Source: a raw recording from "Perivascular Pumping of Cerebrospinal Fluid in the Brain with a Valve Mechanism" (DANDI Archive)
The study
The authors image penetrating branches of the middle cerebral artery in living mice by two-photon microscopy, at two depths (0 and 100 µm), and stimulate the whiskers with air puffs to study functional hyperemia, the blood-flow response to neural activity. They ask how arterial wall motion could pump cerebrospinal fluid along the spaces around these vessels.

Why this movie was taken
It is one of many similar recordings, collected to follow artery width with stimulation at both depths; it was not chosen for what it shows and may be uneventful. It shows a male C57BL/6JRj mouse (310, 104 days old), recording 5, at 0 µm, the upper plane. FITC dye in the blood makes vessel lumens bright, so their width reports vessel diameter; the fluid around the vessels is not labelled. One grayscale panel: the round profile near the centre is the penetrating artery in cross-section, with other vessels around it. Protocol timing: baseline 0 to 30 s, air puffs 30 to 60 s, no stimulus 60 to 91 s. There are 180 frames, each averaging 30 raw frames (about 0.5 s), so heartbeat pulsation is not resolved. Contrast is fixed; motion and bleaching are not corrected. Comb-like edges would be a scan artefact. Scale not recorded; the picture may be rotated or mirrored.

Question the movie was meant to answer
Does the width of the artery's lumen change over the recording, and if so, when relative to the air puffs?

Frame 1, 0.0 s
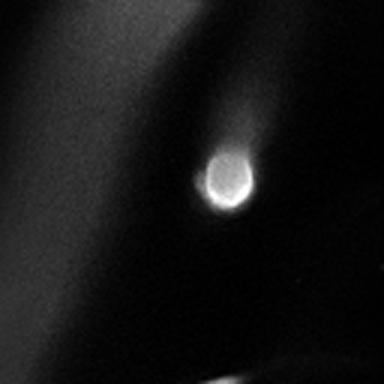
A penetrating branch of the middle cerebral artery dives from the brain surface into the cortex here, carrying FITC-labelled plasma. Smooth muscle around the endothelium sets its calibre: muscle tone holds it partly constricted, and, from other work, active neurons, interneurons and astrocytes release signals that relax the muscle, while endothelial conduction can spread dilation upstream. Outside the wall lies an unlabelled fluid-filled perivascular space, so wall motion can be followed here but fluid movement cannot.

At the start of baseline, the artery is open and perfused, with a sharply bounded, slightly oval lumen. Its core is dimmer than its rim, as expected if red cells, which exclude the dye, crowd the centre and leave a plasma-rich layer at the wall; the thicker bright crescent on one side probably reflects the vessel's bend or tilt. A blurred tail leaving the opposite side is probably the out-of-focus surface segment feeding it. The small bulge on its flank may be a side branch, and the broad dim band nearby is probably a large pial vessel out of focus.

The puffs at 30 s will test whether sensory drive relaxes this wall. One frame gives the reference width, but not whether tone is steady or drifting in spontaneous vasomotion.

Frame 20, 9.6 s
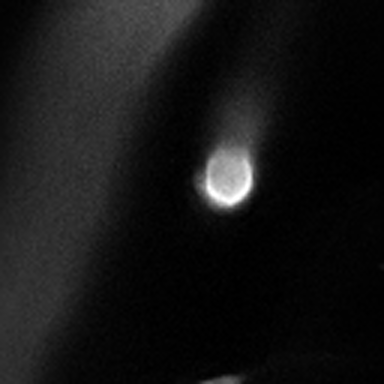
The artery tightens slightly during the first third of baseline. Its FITC-filled lumen keeps its starting width for about 7 s, then narrows by roughly 3 to 4% across the tilt by 9.6 s, as both side walls move inward in opposite directions. Smooth muscle is therefore probably gaining a little tone, either as part of a slow spontaneous oscillation or as a small earlier dilation fades; ten seconds are too short to tell these apart. The first frame thus shows a slightly relaxed artery and is not a settled resting reference.

The wall opposite the feeding segment also moves toward that segment by about as much as a side wall moves in. A true constriction draws every wall inward, but this wall moves more than symmetry requires, so the plane probably also cuts the bend at a slightly different level. That could account for part of the narrowing, and width across the tilt remains the safer measure of tone.

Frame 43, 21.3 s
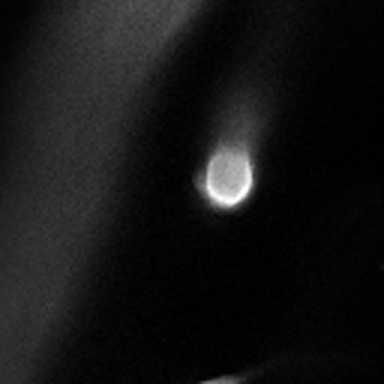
The artery finishes its small early tightening and settles. Its FITC-filled lumen loses only about another 2% across the tilt between 9.6 and 21.3 s and levels out from about 12 s, wandering by 1 to 2% after that, including a slight swell at about 17 to 19 s. In all, it is now about 5% narrower than at the first frame. The record spans about two cycles of typical 0.1 Hz vasomotion, so a large oscillation at that rate is unlikely here, although one of 1 to 2% could be hidden.

Smooth muscle is probably holding a steady tone now, with contractile drive balancing pressure, which leaves room for dilation if the puffs evoke it. This settled width is the fairer reference for any response. The side walls and the wall opposite the feeding segment have all stopped their inward drift, so neither tone nor the cut through the bend is changing much.

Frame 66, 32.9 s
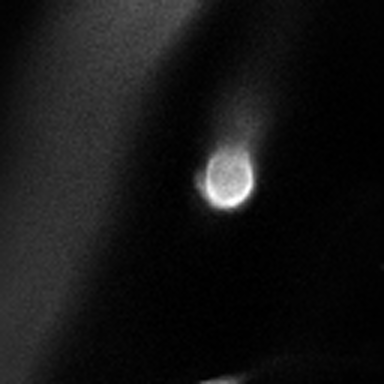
The artery may be starting to dilate: its FITC-filled lumen holds its calibre through the end of baseline and still looks unchanged about 1 s into the puffs. By 32.9 s, about 3 s in, it is slightly wider across the tilt, by perhaps a few percent. Both side walls sit marginally farther apart, and the wall opposite the feeding segment is rounder and slightly farther out.

This timing fits functional hyperemia, in which arterioles in other work begin to widen within about a second or two of sensory drive. If so, falling smooth muscle calcium is probably lowering tone, letting blood pressure push the wall outward into the perivascular space. Which neural, astrocytic or endothelial signal is responsible cannot be seen.

The step is close to what the eye can resolve, and the rim near the feeding segment changes too, so a small focal shift could contribute. Sustained widening through the puffs would favour dilation.

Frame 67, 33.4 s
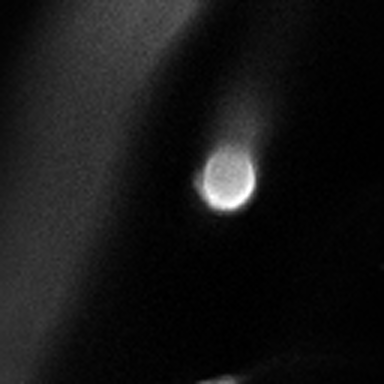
The artery is now clearly dilating, about 3.4 s into the puffs: in half a second its FITC-filled lumen widens by about 5 to 8% across the tilt, to roughly 12% above its settled baseline width. Both side walls move outward in opposite directions, and the wall opposite the feeding segment advances by about the same distance, so sideways drift cannot explain it. The left wall closes on the probable side branch, whose outer edge moves outward about half as far.

This strengthens the functional hyperemia reading. Smooth muscle is probably relaxing quickly, letting blood pressure stretch the wall. If the whole segment widened by 12%, its resistance would already be more than a third below baseline, since resistance varies with the inverse fourth power of diameter. The moving wall probably pushes perivascular fluid aside, though unlabelled fluid cannot show this. Persistence through later frames would separate dilation from a brief movement.

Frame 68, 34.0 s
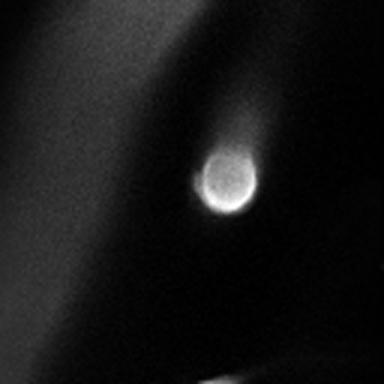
The artery keeps dilating fast 4 s into the puffs: its FITC-filled lumen widens by another 5 to 9% across the tilt, about as much as in the preceding half second, and is now nearly 20% above its settled baseline width. Both side walls again move outward in opposite directions, which sideways drift cannot produce. Two similar steps in the same direction make a brief movement unlikely and support sustained relaxation of the smooth muscle, with pressure stretching the wall as active tension falls. The dilation is not yet slowing.

The wall opposite the feeding segment advances a little more than either side wall does, so the plane probably also cuts the bend slightly differently. The vessel at the field's edge shows no matching shift, so the whole tissue is not simply sliding. The probable side branch is partly covered by the advancing artery wall, while its own outer edge moves outward more than in the last step: it is probably being pushed aside as well as approached.

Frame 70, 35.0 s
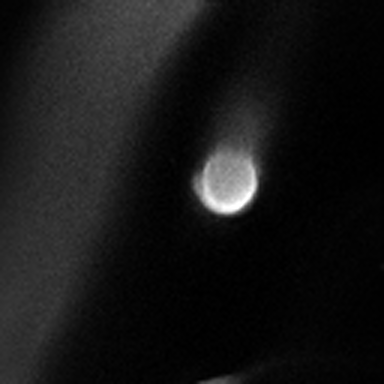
The artery reaches its widest calibre 4.5 to 5 s into the puffs, as its widening slows. Its FITC-filled lumen gains about 2 to 5% across the tilt in this second, most of it in the first half, and now stands about 24% above its settled baseline (20 to 28%, depending on where the wall is drawn). If the whole segment widened this much, resistance would be less than half its baseline value. Smooth muscle tone has probably fallen most of the way to a new balance, where wall stiffness and remaining active tension again offset pressure.

The neighbouring pial vessel's near border has also advanced toward the artery since the dilation began, while the artery's facing wall has moved toward it. The gap therefore closes from both sides, which drift of the whole tissue cannot produce. The pial vessel is probably dilating too, although it is out of focus and local tissue displacement could contribute. The probable side branch bulges farther out, probably pushed aside by the artery.

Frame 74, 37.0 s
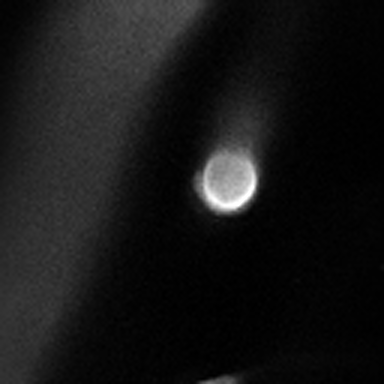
The artery has already begun to give back its dilation 7 s into the puffs. Its FITC-filled lumen peaks at about 35 s and is some 5 to 7% narrower across the tilt by 37.0 s, leaving it about 16% above its settled baseline. There is no plateau: a fast rise of about 2.5 s turns into a decline within roughly a second. Smooth muscle is probably regaining tone while stimulation continues, so the dilating drive has weakened or the stretched muscle is contracting against it.

Most of the narrowing comes from the left wall, which moves inward and uncovers the probable side branch, whose own outer edge moves back with it. The right wall barely moves, so a small sideways displacement may be added to the narrowing. The wall opposite the feeding segment also withdraws. The neighbouring pial vessel's border stays advanced, so its response, if it is a dilation, peaks slightly later than the artery's.

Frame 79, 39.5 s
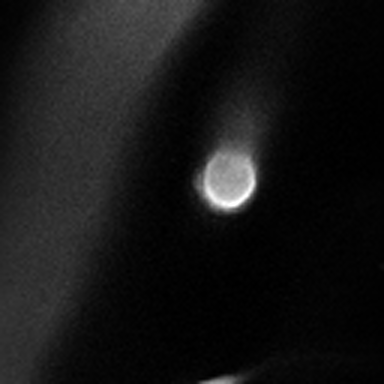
The artery continues to narrow 9.5 s into the puffs: its FITC-filled lumen loses about another 4% across the tilt, as both side walls move inward. It now stands about 11% above its settled baseline, so roughly half of the peak gain has gone within 4.5 s of the peak. The fall is several times slower than the rise between 33 and 34 s. Smooth muscle is probably regaining tone while the stimulus continues, through fading cortical drive or contraction of stretched muscle; neither cause is visible here.

The early peak matches other work, but the decline does not: in awake mice, penetrating arterioles peaked within the first 5 s of whisker stimulation and widened further when it lasted 30 s [PMC9780254]. Whether a second rise follows here remains to be seen. The wall opposite the feeding segment also withdraws, as expected from narrowing, and two opposing side walls moving inward make a focal shift a poor explanation for the whole loss.

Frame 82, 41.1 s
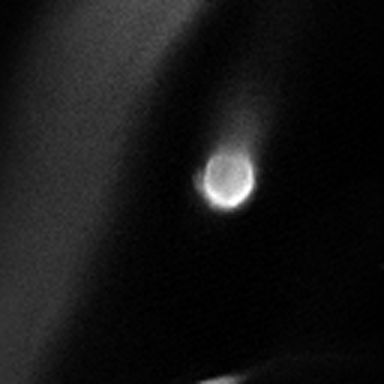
The artery gives back more of its dilation 11 s into the puffs: its FITC-filled lumen narrows by about another 3 to 4% across the tilt in 1.6 s, to roughly 8% above its settled baseline. The right wall moves inward more than the left, so a little sideways movement is probably added. This continues a decline that began soon after the peak at about 35 s, and about two thirds of the peak gain has now gone. Smooth muscle is probably regaining tone while stimulation continues.

The neighbouring pial vessel's border is drawing back as well. If its earlier advance was a dilation, the two vessels are recovering together, which fits a shared loss of dilating drive better than a change confined to one stretch of wall. The wall opposite the feeding segment also withdraws. A focal shift could alter the exact size, but a steady fall over six seconds is too consistent for a fluctuation around a plateau.

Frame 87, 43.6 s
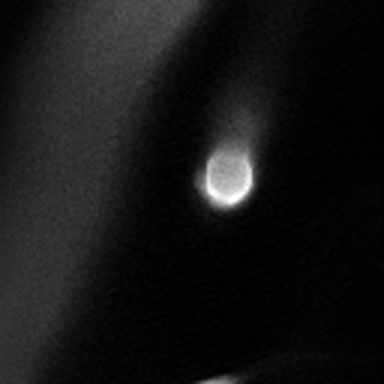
The artery has regained most of its tone while the puffs continue: 13.6 s into stimulation its FITC-filled lumen is about 4 to 6% narrower across the tilt than at 41.1 s. Both side walls move inward in opposite directions, which sideways drift cannot produce. It is now only about 3% wider than its settled baseline and slightly narrower than at the first frame, so nearly nine tenths of the peak gain has gone in under nine seconds.

Smooth muscle is probably contracting again as the dilating drive weakens, through cortical adaptation or a myogenic response to stretch; the movie cannot separate these. The wall opposite the feeding segment has withdrawn to its baseline position, and the neighbouring pial vessel's border has retreated most of the way. Several walls recovering together make a real loss of dilation more likely than a change in the plane through the bend, although the rim there does look different and could affect the last few percent.

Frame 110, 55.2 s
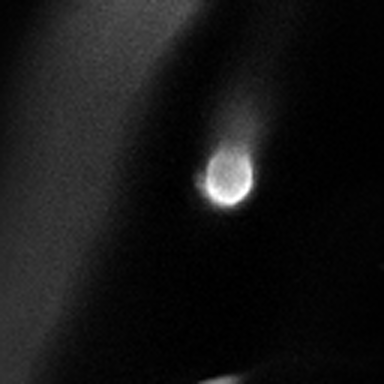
The artery completes its return while the puffs continue. Its FITC-filled lumen stays about 2 to 3% above its settled baseline from 43.6 to about 50 s, then eases down to it by about 53 s and remains there at 55.2 s. A slow tail therefore follows the main recovery, at the limit of what can be resolved. Smooth muscle has probably regained essentially all its resting tone although the whiskers are still being stimulated.

No second rise appears. In awake mice, sustained whisker stimulation brought a second, larger dilation of penetrating arterioles that depended on NMDA receptors and was amplified by astrocyte calcium; with those receptors blocked, diameter fell back quickly after the early peak [PMC9780254]. The late drive may be weak here, or may not reach this upper level of the artery; neither can be seen in this movie. The lumen tapers more toward the feeding segment while the side walls barely move, so a slightly different cut through the bend probably explains that.

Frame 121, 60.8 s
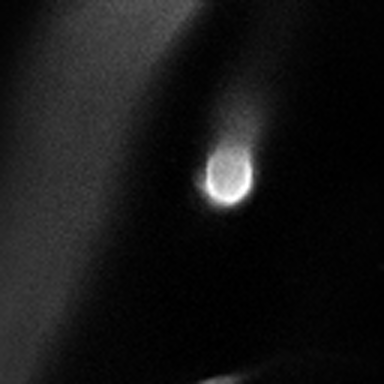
The artery holds its calibre through the last seconds of stimulation and is unchanged 0.8 s after the puffs end: the side walls of its FITC-filled lumen stay the same distance apart across the tilt, within about 1 to 2%. The width matches the settled baseline, so smooth muscle had probably regained its resting tone several seconds before the stimulus stopped.

The missing response to puff offset is not yet informative. Dilating signals must fade and muscle calcium must recover before the wall can constrict, and in other work arterioles take seconds to return after stimulation ends. With the artery already back at its baseline width, any further narrowing would mean that a small dilating drive had persisted, or that tone was rising above its earlier level.

The far wall creeps slightly toward the feeding segment. With the side walls steady, a slightly different cut through the bend probably explains this.

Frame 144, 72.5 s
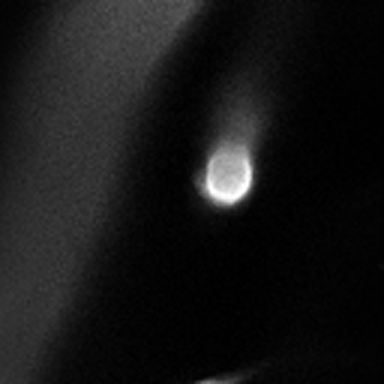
The artery makes only a small, late adjustment after the puffs end. Its FITC-filled lumen holds its width until about 64 s, then narrows by about 2% across the tilt by 68 s and stays near that width at 72.5 s, slightly below its settled baseline. In other work, arterioles commonly narrow within several seconds of offset, so this may be the withdrawal of a small remaining dilating drive, or a slight undershoot. It is tiny beside the early response of about a quarter of the resting width, which had already been lost during stimulation: the main dilation was an early transient and did not last through the stimulus.

The change is also small enough to have another cause. The wall opposite the feeding segment and the vessel at the field's edge both creep toward the feeding segment over this period, so the tissue is probably drifting slowly through the plane. Smooth muscle is otherwise probably near its resting tone, with contraction again balancing pressure.

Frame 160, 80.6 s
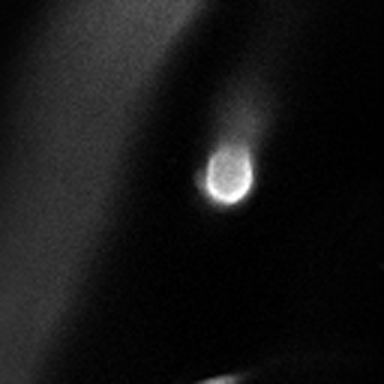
The artery keeps a steady calibre 20 s after the puffs end: the side walls of its FITC-filled lumen remain as far apart across the tilt as at 72.5 s, within about 1 to 2%. It sits about 1 to 2% below its settled baseline, so no dilation remains. Twenty seconds is longer than arterioles usually take to return in other work, so a delayed constriction of any size is no longer expected. Smooth muscle has probably returned to its resting tone or a shade above it, with contraction again balancing pressure; no large undershoot or vasomotion is visible.

Since about 55 s the wall opposite the feeding segment has crept toward that segment, and the vessel at the field's edge has drifted the same way. Slow tissue movement therefore explains this better than local contraction, and it may also account for the last percent or two of width.

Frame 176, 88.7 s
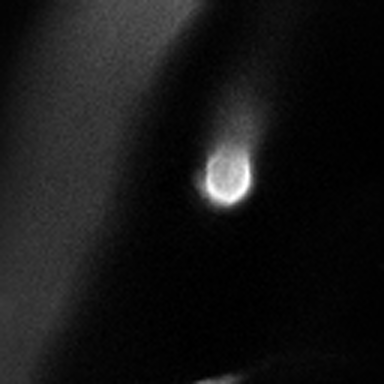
The artery is at most slightly narrower near the end of the recording, almost 29 s after the puffs stop. The side walls of its FITC-filled lumen hold their separation until about 86 s, then come perhaps 1 to 2% closer, which is no more than the usual frame-to-frame scatter. The right wall moves inward while the left stays nearly put, so a little sideways movement or a different cut through the bend could explain it.

If the narrowing is real, smooth muscle may be gaining a little tone through spontaneous vasomotion; it comes too late to look like a response to puff offset. The overall reading stands: the clear dilation is an early transient, starting about 3 s into the puffs, peaking at 5 s and mostly lost by 43.6 s, while stimulation continued.

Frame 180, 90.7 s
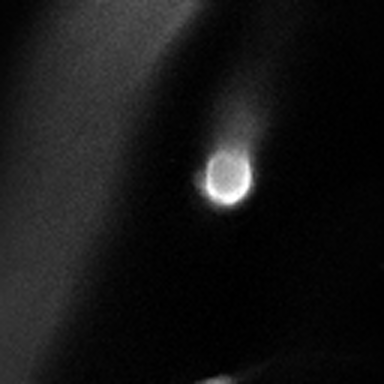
The artery ends the recording at a steady calibre, almost 31 s after the puffs stop. The side walls of its FITC-filled lumen stay as far apart across the tilt as at 88.7 s, within about 1 to 2%; if anything, the right wall sits marginally farther out. The slight narrowing noted then does not continue, so it was more likely a small fluctuation or a different cut through the bend than the start of constriction. Smooth muscle is probably still holding near-resting tone against pressure, since the artery is within about 1 to 2% of its settled baseline.

The lumen therefore did change width. It began to widen about 3 s into the puffs, peaked roughly 24% above baseline at 35 s, began to narrow within about a second and had lost nearly nine tenths of the gain by 43.6 s. It was back at baseline by about 53 s, before the puffs ended, and offset was followed only by a narrowing of about 2%. One trial cannot prove that the puffs caused the dilation, though its timing fits functional hyperemia.

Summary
Smooth muscle around this penetrating artery sets its calibre by balancing contraction against blood pressure, and the FITC-filled lumen reports the result. The artery began about 5% wider than its later baseline, tightened between about 7 and 12 s, and then held a steady width to the end of baseline, with no large vasomotion. It first widened clearly at 32.9 s, about 3 s into the puffs, and rose fast to a peak about 24% above settled baseline at 35.0 s (20 to 28%, depending on where the wall is drawn). The muscle had probably relaxed, letting pressure stretch the wall outward. The artery did not hold this width: it began narrowing within about a second, stood about 16% above baseline at 37 s and 11% at 39.5 s, had only about 3% left at 43.6 s, and was back at baseline by about 53 s, while the puffs continued. It then narrowed by about 2% between 64 and 68 s and stayed near that width to 90.7 s. The near border of the neighbouring pial vessel moved toward the artery and back on a similar time course. The cut through the bend also changed, so outline changes along the tilt are less trustworthy than width.

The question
Yes. The lumen widened from about 3 s after the puffs began, peaked at 5 s, and returned to baseline before the puffs ended at 60 s. Compare 28.4 s with 35.0 s for the dilation, and with 43.6 and 55.2 s for the return. Puff offset brought no clear response, only about 2% of narrowing some 4 s later, which slow tissue drift could also produce. The movie answers clearly that the width changed and when. It answers only partly whether the puffs caused it, because this is one trial without an unstimulated control. Recordings from other mice help: one upper-plane artery peaked about 20% wider at 34 s, and a deeper one about 10% wider at about 35 s, so chance vasomotion is unlikely. Arousal is not excluded. Opposite side walls moved apart, so sideways drift cannot explain the rise. A focal shift may alter the exact size, but explains the whole rise and fall poorly.

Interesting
1. The artery rose in about 2.5 s but took about 4.5 s to lose half its gain, with a tail lasting to about 53 s. In a model, such asymmetric dilations, fast out and slow back, can drive net directional flow in the space around the vessel [PMC9107702]. I am confident of the time course; fluid flow is not visible here. Labelled fluid or particles would test it.

2. The dilation faded under continued stimulation. In awake mice, penetrating arterioles instead dilated further during 30 s of whisker stimulation, with NMDA receptors and astrocytes supporting the late phase [PMC9780254]. Cortical adaptation, myogenic recontraction, weak late drive or this shallow level could explain the difference; the cause is a guess. Running at puff onset, reported in the same study, could also have added to the early peak. Imaging neuronal, astrocytic and muscle calcium with diameter, while tracking movement and pupil over repeated trials and sham puffs, would separate these.

3. The pial vessel's border advanced toward the artery while the artery's facing wall moved toward it, so the gap closed from both sides. The pial vessel probably dilated too, peaking about a second later, but it is out of focus and local tissue displacement is possible. If real, the fluid and tissue between them may be squeezed from two sides. Imaging the pial vessel in focus with labelled fluid would show whether this happens.

